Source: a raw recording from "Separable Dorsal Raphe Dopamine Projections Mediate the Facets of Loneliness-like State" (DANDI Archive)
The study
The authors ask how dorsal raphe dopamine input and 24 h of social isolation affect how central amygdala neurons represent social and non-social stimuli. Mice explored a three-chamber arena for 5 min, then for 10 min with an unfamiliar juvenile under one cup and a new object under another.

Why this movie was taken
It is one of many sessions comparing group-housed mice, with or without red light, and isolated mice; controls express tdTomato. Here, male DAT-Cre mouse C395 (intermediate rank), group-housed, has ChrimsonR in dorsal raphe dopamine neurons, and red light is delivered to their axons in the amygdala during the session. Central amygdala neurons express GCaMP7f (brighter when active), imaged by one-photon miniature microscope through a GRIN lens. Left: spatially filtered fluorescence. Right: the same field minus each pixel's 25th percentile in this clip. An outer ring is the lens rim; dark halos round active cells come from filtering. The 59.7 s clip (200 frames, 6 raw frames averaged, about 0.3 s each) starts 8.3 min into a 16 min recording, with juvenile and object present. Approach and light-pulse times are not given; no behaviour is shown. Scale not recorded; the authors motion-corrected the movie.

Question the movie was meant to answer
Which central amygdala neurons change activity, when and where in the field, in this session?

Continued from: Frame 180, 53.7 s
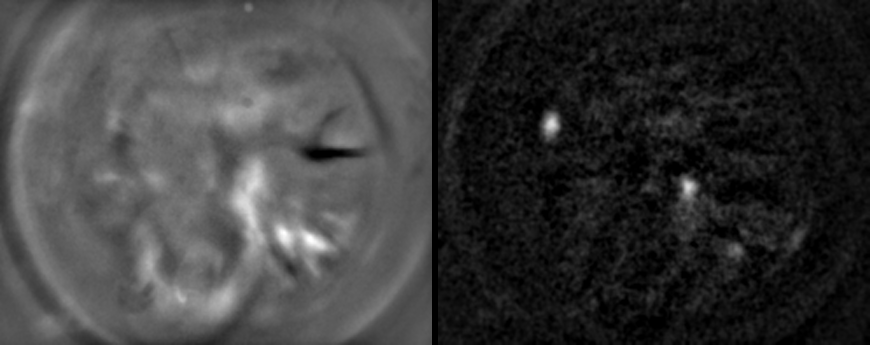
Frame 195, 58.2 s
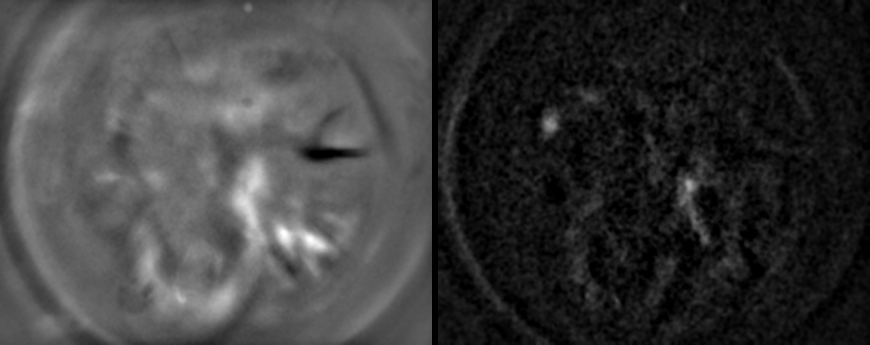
The two sustained neurons follow different courses: the dominant one keeps tapering while the column one holds. The dominant soma dims gradually and is at about a quarter of its peak by 58.2 s, about 22 s after onset, so spiking is probably sparse. The column soma stays compact and bright to 57.9 s, only slightly below its plateau; it dips at 58.2 s, when movement returns, so that step is not safe evidence of less firing. The column cell does not strengthen as the dominant one fades, so mutual suppression gains no support.

Other cells still fire briefly. The neuron above the dark streak is active again at 55.8–56.7 s and faint by 57.6 s, another short burst in its usual place. The dim spot beside the dominant soma from 56.7 s is the upper cell, at the site where it fired near 12, 19, 23 and 26 s. The cluster spot seen at 53.7 s peaks at 54.0 s and fades by 55.2 s, the shape of a brief transient.

The thin line below the column soma comes and goes, changes course and is prominent at 58.2 s while the soma dims and rim signal rises. This favours moving tissue, although an underlying dendrite is not excluded.

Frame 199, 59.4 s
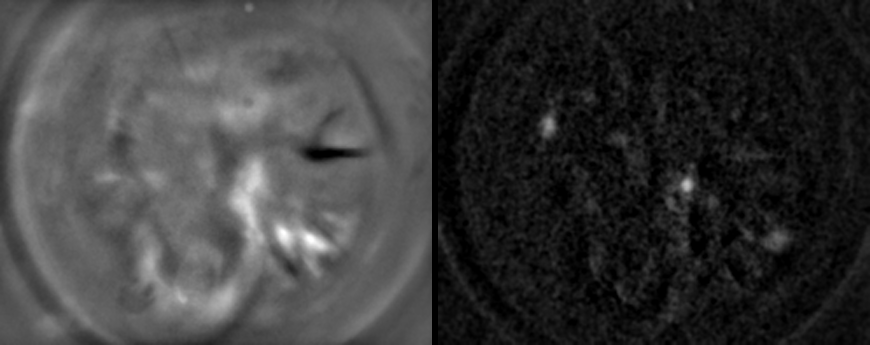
The two sustained neurons are still active as the clip nears its end, while another cell may be joining them. The column soma stays compact and bright from 58.5 to 59.4 s, recovering from its dip at 58.2 s, which was therefore mostly movement. The dominant soma holds at a modest level about 23 s after onset, consistent with sparse continued spiking.

The thin line below the column soma fades at 58.5 s and is gone by 58.8 s while the soma persists, again favouring moving tissue over dendritic calcium.

Beyond the outer side of the finger-like cluster, a signal emerges by 59.1 s and becomes soma-sized at 59.4 s. It lies more than a soma-width from the neuron that fired near 18, 38 and 45 s, which stays at baseline, so this would be a different cell, active here for the first time in the clip. Rim signal returns in the same frame, so movement may contribute. The upper cell, beside the dominant soma, weakens, consistent with a small burst ending. No trigger can be assigned to these changes without behaviour or light times.

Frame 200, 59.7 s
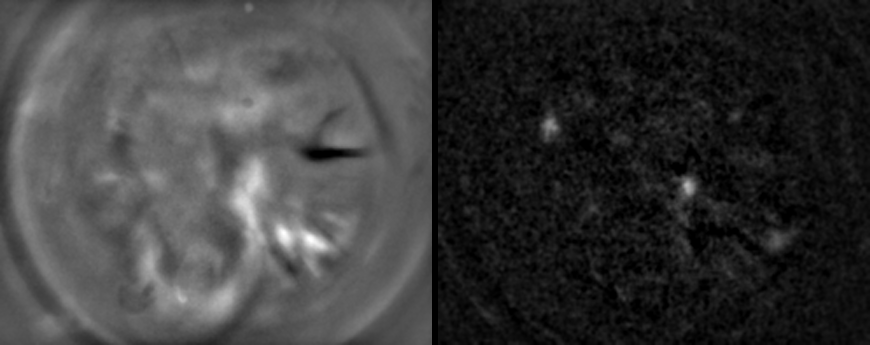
The clip ends with the same few neurons active and at most one newcomer. The column soma remains bright, about 10 s after it became active, and the dominant soma holds its modest level about 23 s after onset, so both are probably still spiking, the latter sparsely. The column soma looks slightly broader, but dark borders around it and toward the cluster suggest shifted tissue rather than a stronger response.

The signal beyond the cluster's outer side persists as most of the rim signal weakens, which slightly favours real firing of a new cell there, but it is less compact and lies beside one of those borders, so it stays a candidate. A faint spot above the dark streak, near the neuron that fired there repeatedly, is too weak to call a transient.

Across the minute, sparse neurons fired in overlapping groups, several of them more than once at the same site, with durations from brief bursts to over 20 s. This fits partly shared input plus cell-specific drive or excitability, but cannot show whether dopamine axons or social contact supplied it.

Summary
Central amygdala neurons are mostly GABAergic and receive many inputs, including dorsal raphe dopamine axons. GCaMP7f reports calcium entering as they spike. Throughout the minute, activity stayed sparse and moved among small, overlapping groups drawn partly from the same cells. The first neuron had four transients, already high at 0 s and peaking near 7.5, 19.2 and 38.7 s. A round cluster-side neuron fired near 18, 38 and 45 s, and a small neuron above the dark streak at least six times. An upper and a lower cell started together at about 12.3 s and again at 26.1 s. A gap neuron peaked near 18 s, and at 20.4–20.7 s a larger group began within two frames. After a quiet spell, the first neuron and its opposite-side upper partner switched on near 36.3 s. The upper neuron rose to a peak near 42.6 s, then declined slowly to about a fifth of it by 59.7 s. A column neuron joined at 49.8 s and was still bright at the end. Cells often started together but faded separately, each at its own rate, which fits partly shared input plus cell-specific drive or calcium handling. Brain movement caused many of the streaks.

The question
The movie answers when and where for the compact neurons, but not why. The clearest are the first neuron (0, 7.5, 19.2 and 38.7 s), the cluster-side neuron (18, 38 and 45 s), the gap neuron (18 s), the dark-streak soma (21.0 s), the cluster-edge cell and the first neuron's neighbour (21.6 s), the upper neuron (36.3 s to the end) and the column neuron (49.8 s to the end). Onsets in different cells fell within one frame of each other 14 times, against about 5 expected when each cell's hand-marked onsets are shifted at random, so the grouping is probably real. Streaks, the diffuse gap patch and the cluster signal at 59.7 s remain uncertain, and subtracting each pixel's 25th percentile could hide steady firing. One-minute clips from the same mouse without red light, group-housed and isolated, also show sparse compact activity (roughly 13 and 11 round sites, against 17 here by the same rough count), so this pattern does not require the light. Without behaviour or light times, no change can be assigned to juvenile, object or dopamine input.

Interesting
1. The opposite-side upper neuron rose for about 6 s and then declined with a time constant near 11 s, against about 1–5 s in other cells. It could hold a persistent state through intrinsic excitability or prolonged input. I am confident of the duration, not the cause. Aligning events with behaviour and light, then recording such cells in slices with dopamine receptors blocked, would test this.

2. The same neurons recur in different company: the first neuron fired with the cluster-side neuron near 18 and 37 s, but without it at 7.5 s, and the cluster-side neuron fired without the first at 45 s. I am confident that the sites are shared and unsure what the grouping means. Cell-by-cell traces across the whole session, compared with time-shifted data, would test it.

3. The upper and column neurons were active together for over 9 s, so neither fully silenced the other. In slices of the lateral central amygdala about 29% of tested pairs are connected by inhibition, and one cell can halt firing in another (PMC5364643), so this pair may be unconnected or may share a drive strong enough to override it. The overlap is clear, but its cause is a guess. Paired recordings, or activating one cell while imaging the other, would measure inhibition directly.

